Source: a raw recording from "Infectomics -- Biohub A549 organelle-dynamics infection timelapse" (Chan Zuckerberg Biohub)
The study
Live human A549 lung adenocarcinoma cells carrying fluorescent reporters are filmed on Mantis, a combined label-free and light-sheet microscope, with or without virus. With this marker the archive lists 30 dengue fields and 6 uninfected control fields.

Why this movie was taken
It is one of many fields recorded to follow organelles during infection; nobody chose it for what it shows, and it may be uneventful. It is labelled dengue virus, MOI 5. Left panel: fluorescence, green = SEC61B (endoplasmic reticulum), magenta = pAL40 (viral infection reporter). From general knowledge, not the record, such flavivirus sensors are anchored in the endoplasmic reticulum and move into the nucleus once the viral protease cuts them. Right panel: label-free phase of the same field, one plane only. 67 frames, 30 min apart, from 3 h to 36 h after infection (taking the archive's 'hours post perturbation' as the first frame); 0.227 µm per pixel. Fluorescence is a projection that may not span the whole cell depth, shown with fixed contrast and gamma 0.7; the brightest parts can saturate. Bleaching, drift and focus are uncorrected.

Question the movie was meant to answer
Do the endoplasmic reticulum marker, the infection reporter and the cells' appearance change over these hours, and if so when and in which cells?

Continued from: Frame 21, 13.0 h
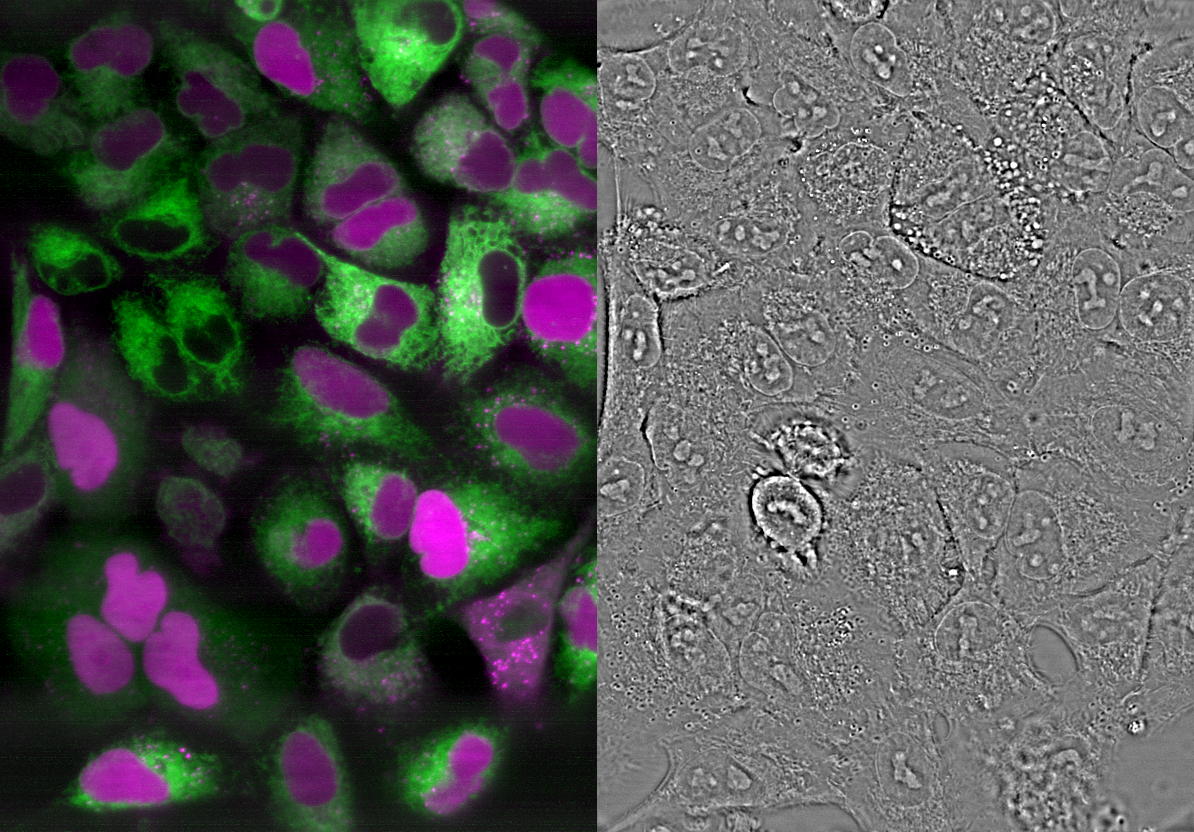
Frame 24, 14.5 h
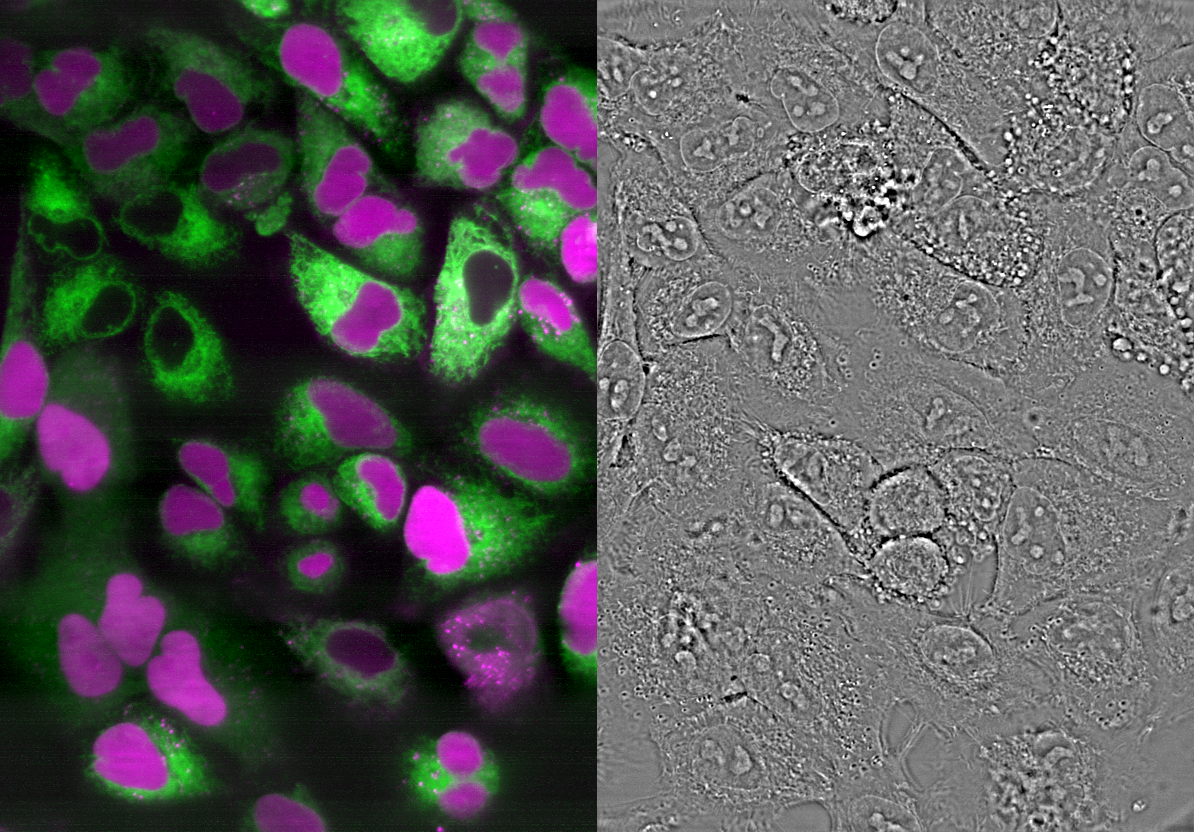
Division now shows that much of the nuclear pAL40 is mobile. The two rough bodies of 13.0 h flattened into daughters with ER-rimmed nuclei by 13.5 h, so that was division, not death. The bright-nucleus cell at the right edge lost its nuclear pAL40 by 13.5 h, was rounded at 14.0 h, and was probably replaced by two bright-nucleus daughters at 14.5 h. A cell left of the brightest nucleus also rounded by 14.0 h, with pAL40 spread through it around a dark bar, probably chromosomes. Its daughters already have pAL40-filled nuclei at 14.5 h. Envelope breakdown probably spills soluble sensor, which is re-imported within about 30 min, so this recovery is not fresh cleavage.

Fresh release shows in interphase cells. Both third-division sisters brighten further. The SEC61B-bright daughters of the first division now part: one nearly doubles its nuclear pAL40, while its tall sister keeps a dark nucleus within sensor-rich cytoplasm. Equal inheritance therefore does not set the outcome. The puncta-rich cell's nucleus also stays dark. An upper cell with an indented nucleus has left its place, and a blebbing body lies nearby; its fate is unclear.

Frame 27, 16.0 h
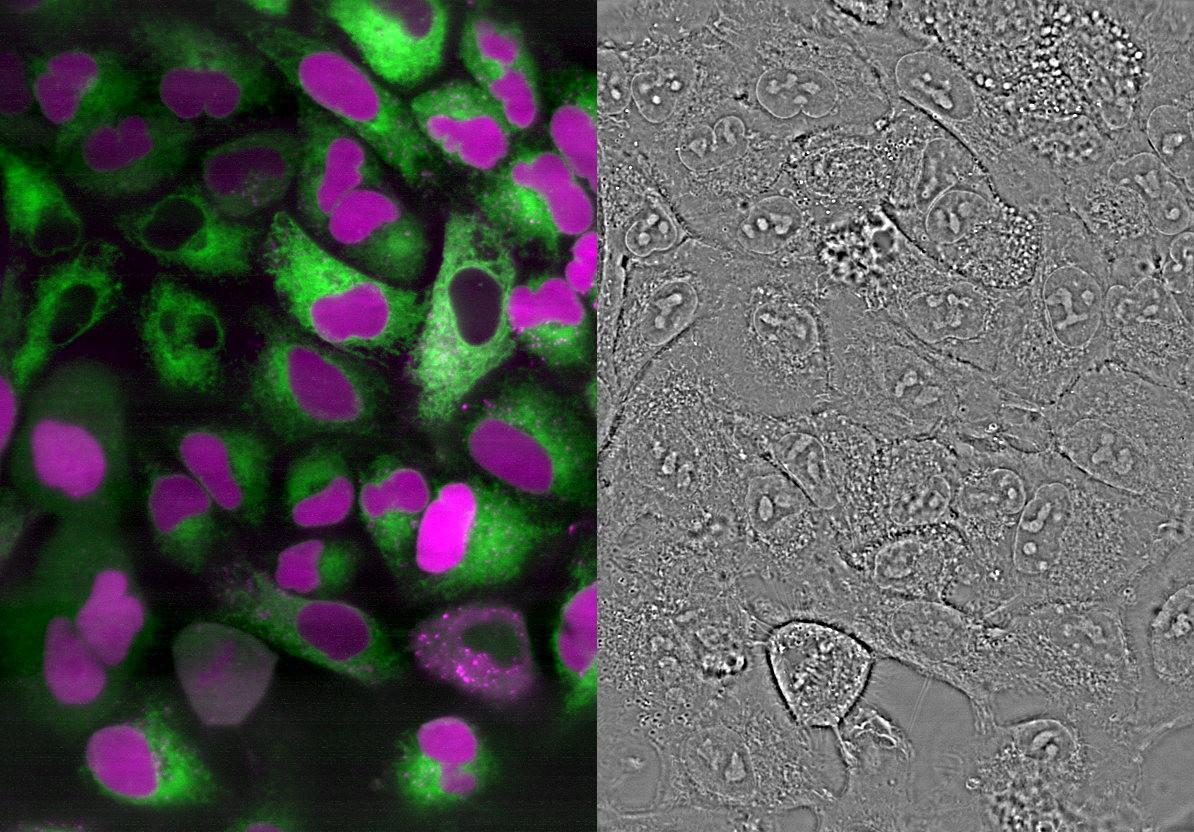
The mobility of the released sensor is shown again by a cell in the lower cluster. Its nucleus held concentrated pAL40 through 15.0 h, but by 15.5 h the signal fills a still-spread cell, and at 16.0 h the cell has rounded. Envelope breakdown probably freed soluble sensor before full rounding. A faint pAL40-enriched band now crosses the cell, perhaps sensor weakly associated with aligned chromosomes; division itself is not yet visible.

The daughters seen at 14.5 h continue leaving mitosis. Their nuclei enlarge while staying filled with pAL40, consistent with continuing import, and their ER gathers to one side as they spread.

Among non-dividing cells, the one beside the puncta-rich cell gains nuclear pAL40 gradually, favouring slow sensor release over mitotic mixing. The puncta-rich and tall SEC61B-rich cells keep dark nuclei, so release remains uneven. ER stays continuous in these cells. The upper blebbing body, with SEC61B-positive blebs at 15.0 h, compacts without respreading, so it is probably a dying cell or its remnant; nothing links it to infection.

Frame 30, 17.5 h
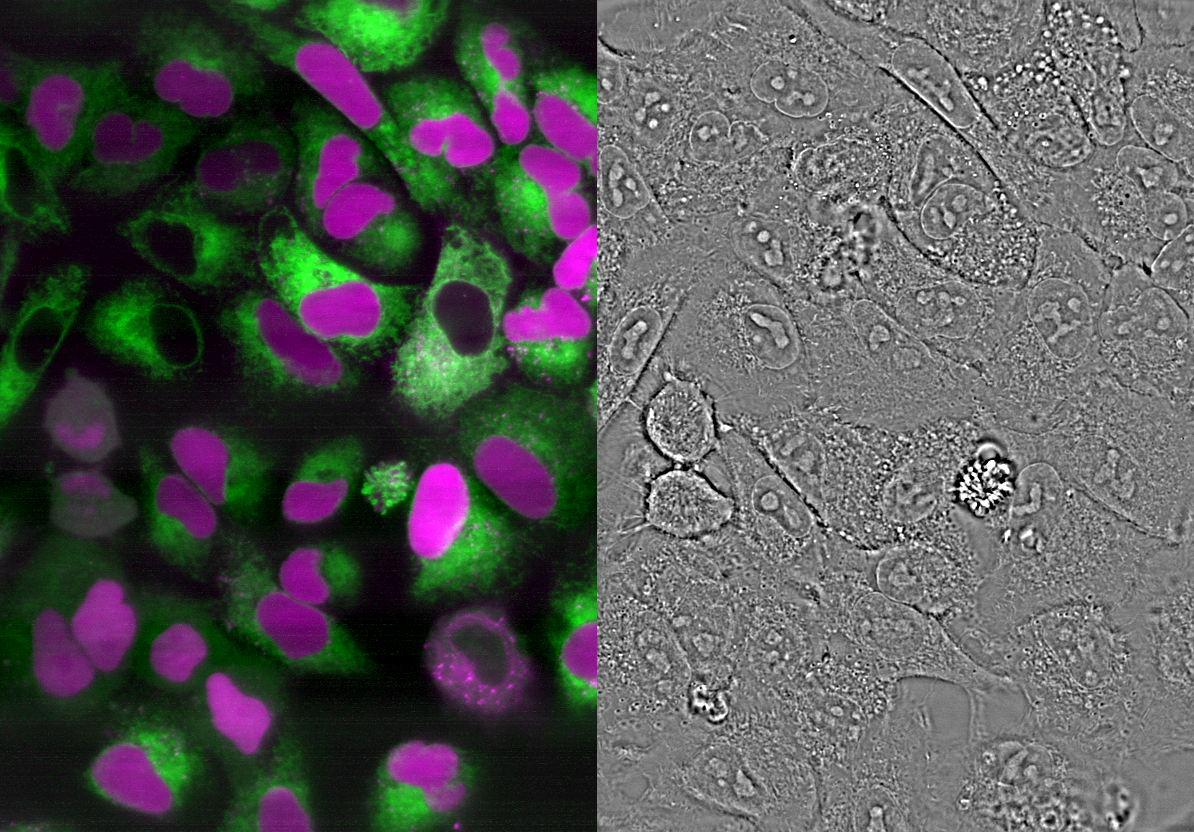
Death and division now separate two fates among cells with nuclear pAL40. The dimmer sister from the second division, pressed against the brightest nucleus, contracts and blebs by 17.0 h, its ER clumping around a shrinking nucleus. By 17.5 h it is a knobbly, refractile body without a recognisable nucleus, probably dying, perhaps by apoptosis. Its nucleus had held moderate pAL40, so infection could contribute, but its much brighter sister survives: that nucleus was bent into a crescent during the collapse and is oval again within 30 min.

The lower-cluster cell did divide, with pAL40-filled nuclei in both daughters by 16.5 h. A left-edge cell follows, releasing its nuclear sensor on rounding at 17.0 h and splitting by 17.5 h. pAL40 concentrates on its two separating masses while still diffuse in the cytoplasm, suggesting chromatin binding or early re-import.

Most nuclei now exceed their cytoplasm in pAL40 by more than half. The puncta-rich and tall cells remain exceptions. Nuclei in uninfected fields of this experiment stay darker than cytoplasm at the same ages, which argues against general leak, although those wells look different in other ways.

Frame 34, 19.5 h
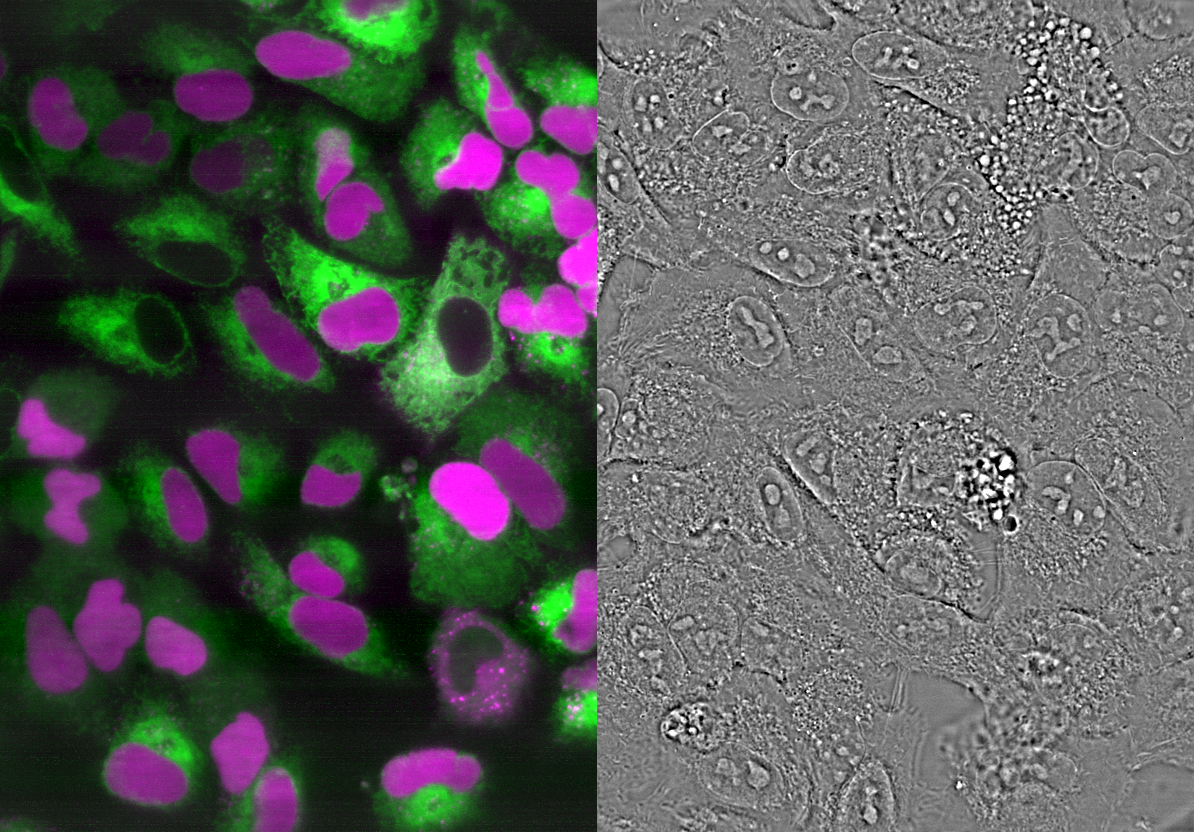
Sensor conversion changes little over these two hours; recovery from division and clearance of a dead cell dominate. The left-edge daughters refill their nuclei with pAL40 by 18.0 h and flatten, again showing rapid return of mobile sensor after mitosis. Their nuclei remain angular and lobed at 19.5 h, so shape recovers more slowly than import. A right-edge cell probably divides too: it rounds at 18.0 h, and two SEC61B-rich cells with nuclear pAL40 lie there by 19.5 h, though the field edge cuts them off.

The collapsed small cell never respreads. Its SEC61B-positive body breaks into shrinking fragments, confirming death, though not its cause. The brightest cell beside it instead spreads and its compact ER thins out, with its nucleus turning; saturation hides any further pAL40 gain.

The puncta-rich and tall SEC61B-rich cells still keep dark nuclei. Gaps look wider in the latter's upper ER, perhaps vacuoles or stretched network, but it shows no sensor release.

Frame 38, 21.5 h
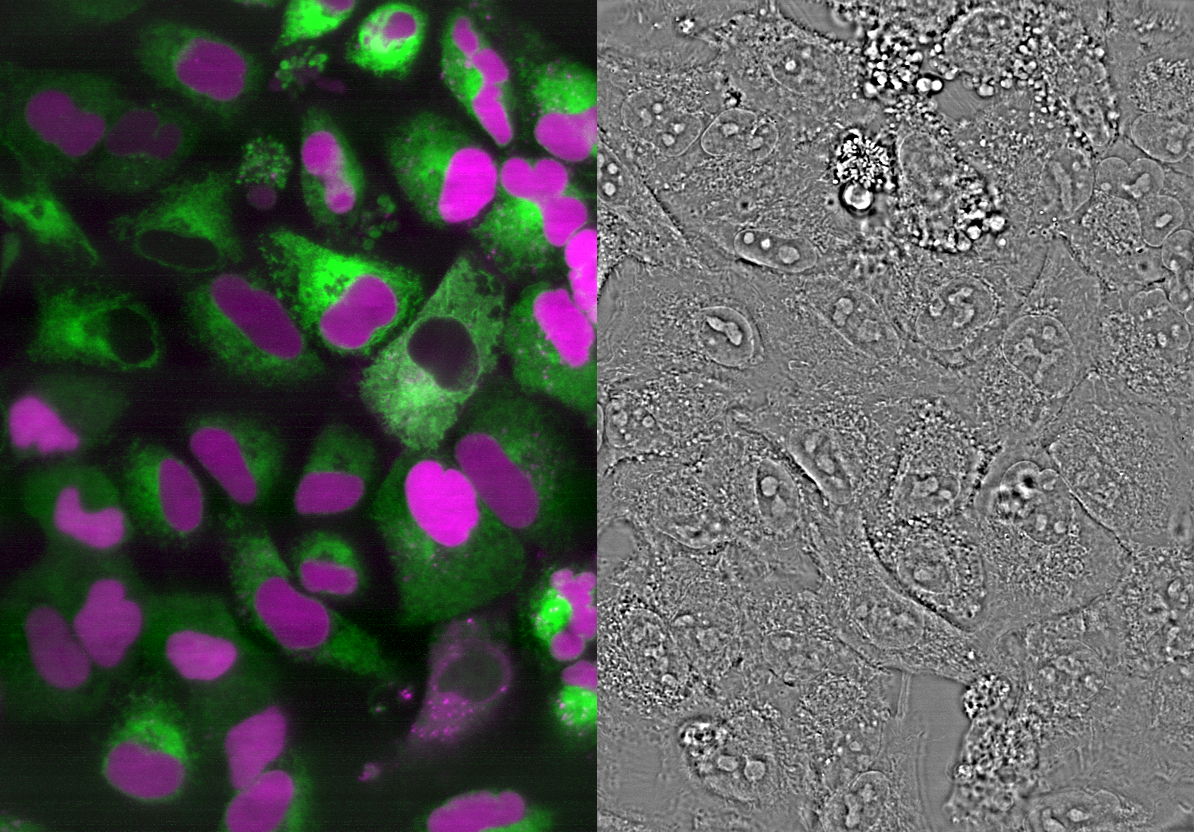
Cell death now moves to the upper sheet, where three cells collapse. A dim-nucleus cell still spread at 20.0 h has become SEC61B-positive blebs by 20.5 h and a compact refractile body with a small pAL40-bearing remnant by 21.0 h. Another, with more nuclear pAL40, shrinks at 21.0 h and is fragments by 21.5 h. The third is one of the two apposed daughters of the third division: its notched, pAL40-filled nucleus is intact at 21.0 h and gone at 21.5 h, leaving SEC61B-positive blebs and refractile vesicles against its sister, which keeps a continuous ER and a pAL40-positive nucleus. Such fast blebbing suggests apoptosis. Infection could contribute, but the brightest-nucleus cell survives, and of the two apposed sisters, both converted, only one dies, so nuclear pAL40 level does not simply predict death.

A SEC61B-rich cell at the upper edge instead rounds by 20.5 h and has probably divided, with two pAL40-positive nuclei nearby by 21.0 h.

The puncta-rich cell elongates and leaves pAL40 fragments behind, but its nucleus stays dark. So does the tall cell's, whose ER gaps narrow again, favouring temporary network stretching over lasting vacuoles.

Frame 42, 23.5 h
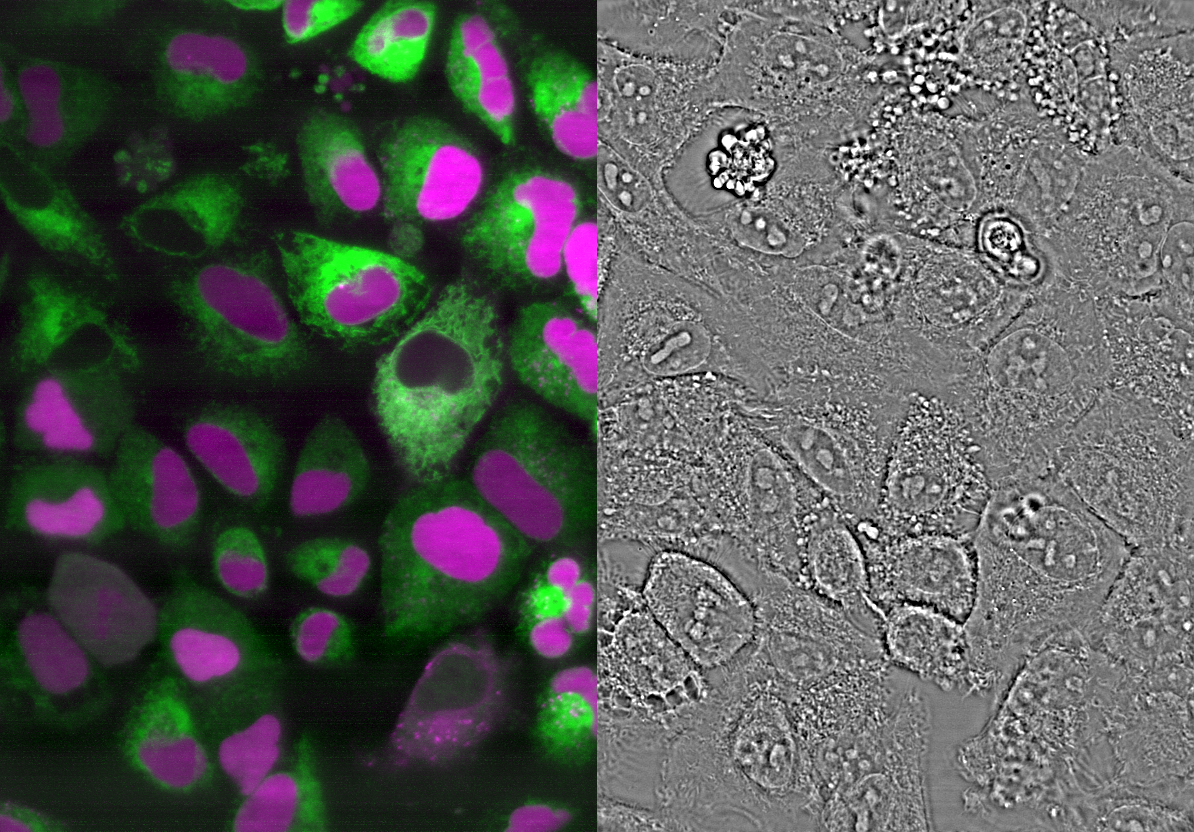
Division again redistributes sensor that was already freed, with no clear new cleavage. The spindle-shaped cell left of the brightest-nucleus cell held pAL40 in an intact nucleus at 22.0 h. By 22.5 h it had contracted, with pAL40 throughout the cell, and by 23.0 h it was two rounded cells. Both daughters have pAL40-filled nuclei at 23.5 h, suggesting import resumes within about 30 min of division. A lower-left cell is probably starting the same sequence: pAL40 now fills its still-spread body around a faint central patch.

The brightest nucleus itself loses about a quarter of its pAL40 signal from 21.5 to 23.5 h without dividing, while a bright nucleus higher in the sheet does not visibly dim. Nuclear sensor may therefore turn over, or be made more slowly, in this spreading cell.

Death continues too. An upper-left cell with a dim nucleus breaks into SEC61B-positive blebs by 22.5 h and rounds into a refractile cluster, again showing that little nuclear pAL40 does not protect. The surviving third-division sister keeps a continuous ER and a pAL40-positive nucleus, while its dead sister's remains compact and shift aside.

The puncta-rich and tall cells keep dark nuclei.

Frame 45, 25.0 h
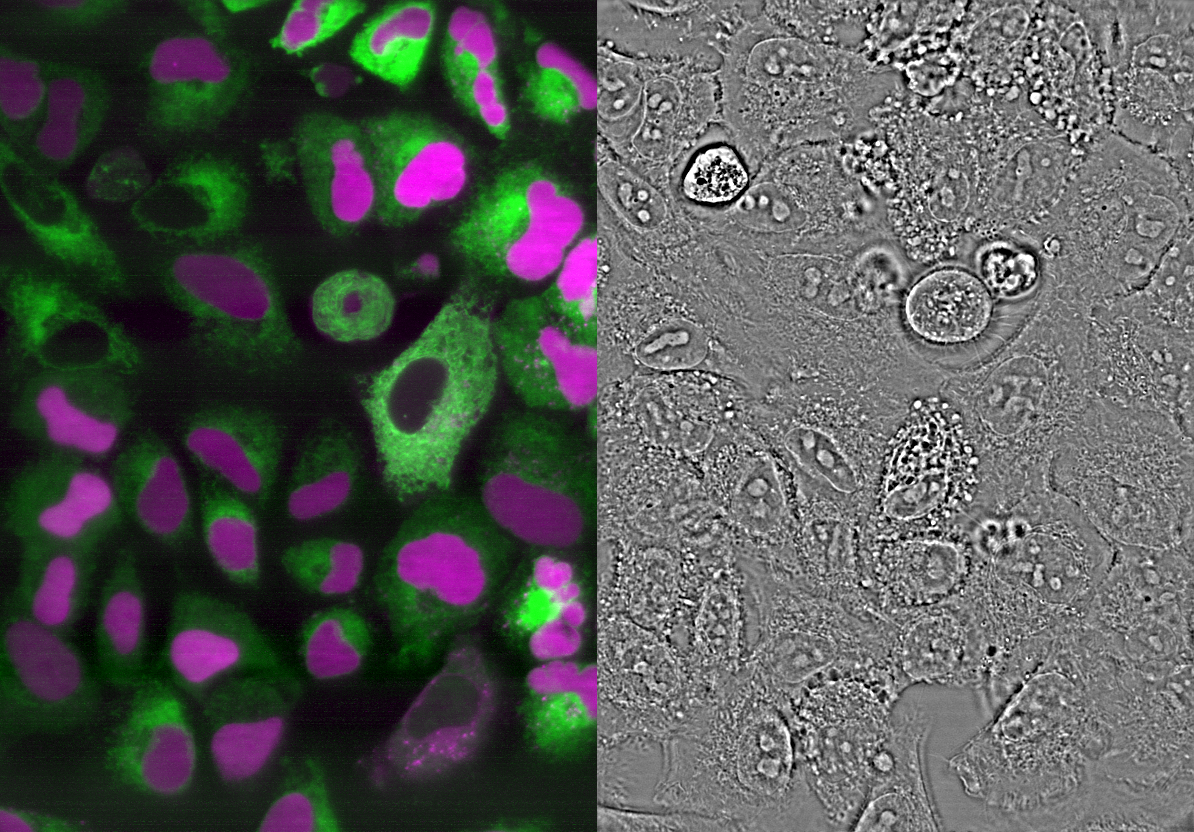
Mitosis again moves already-freed sensor. The lower-left cell divided as predicted: by 24.0 h it was cleaving and blebbing, by 24.5 h both daughters had pAL40-filled nuclei, and by 25.0 h they had spread. The daughters born around 23.0 h also flatten, with enlarging nuclei.

A SEC61B-rich cell beside the tall cell has probably entered mitosis. ER-marked lines cross its pAL40-filled nucleus at 24.0 h. By 24.5 h the cell has contracted and most nuclear pAL40 has gone, and by 25.0 h it is a smooth sphere with curved ER layers around a small pAL40-bearing clearing, probably chromosomes. Its smooth outline argues against the blebbing death seen earlier, but division would settle it.

Below the tall cell, a neighbour with a modest pAL40 nucleus fills with phase-bright vesicles by 24.5 h, its nucleus pressed to one end. This may be stress vacuolation; a viral cause is unproven. The upper-left dead cluster consolidates without respreading, while the tall and puncta-rich cells keep dark nuclei.

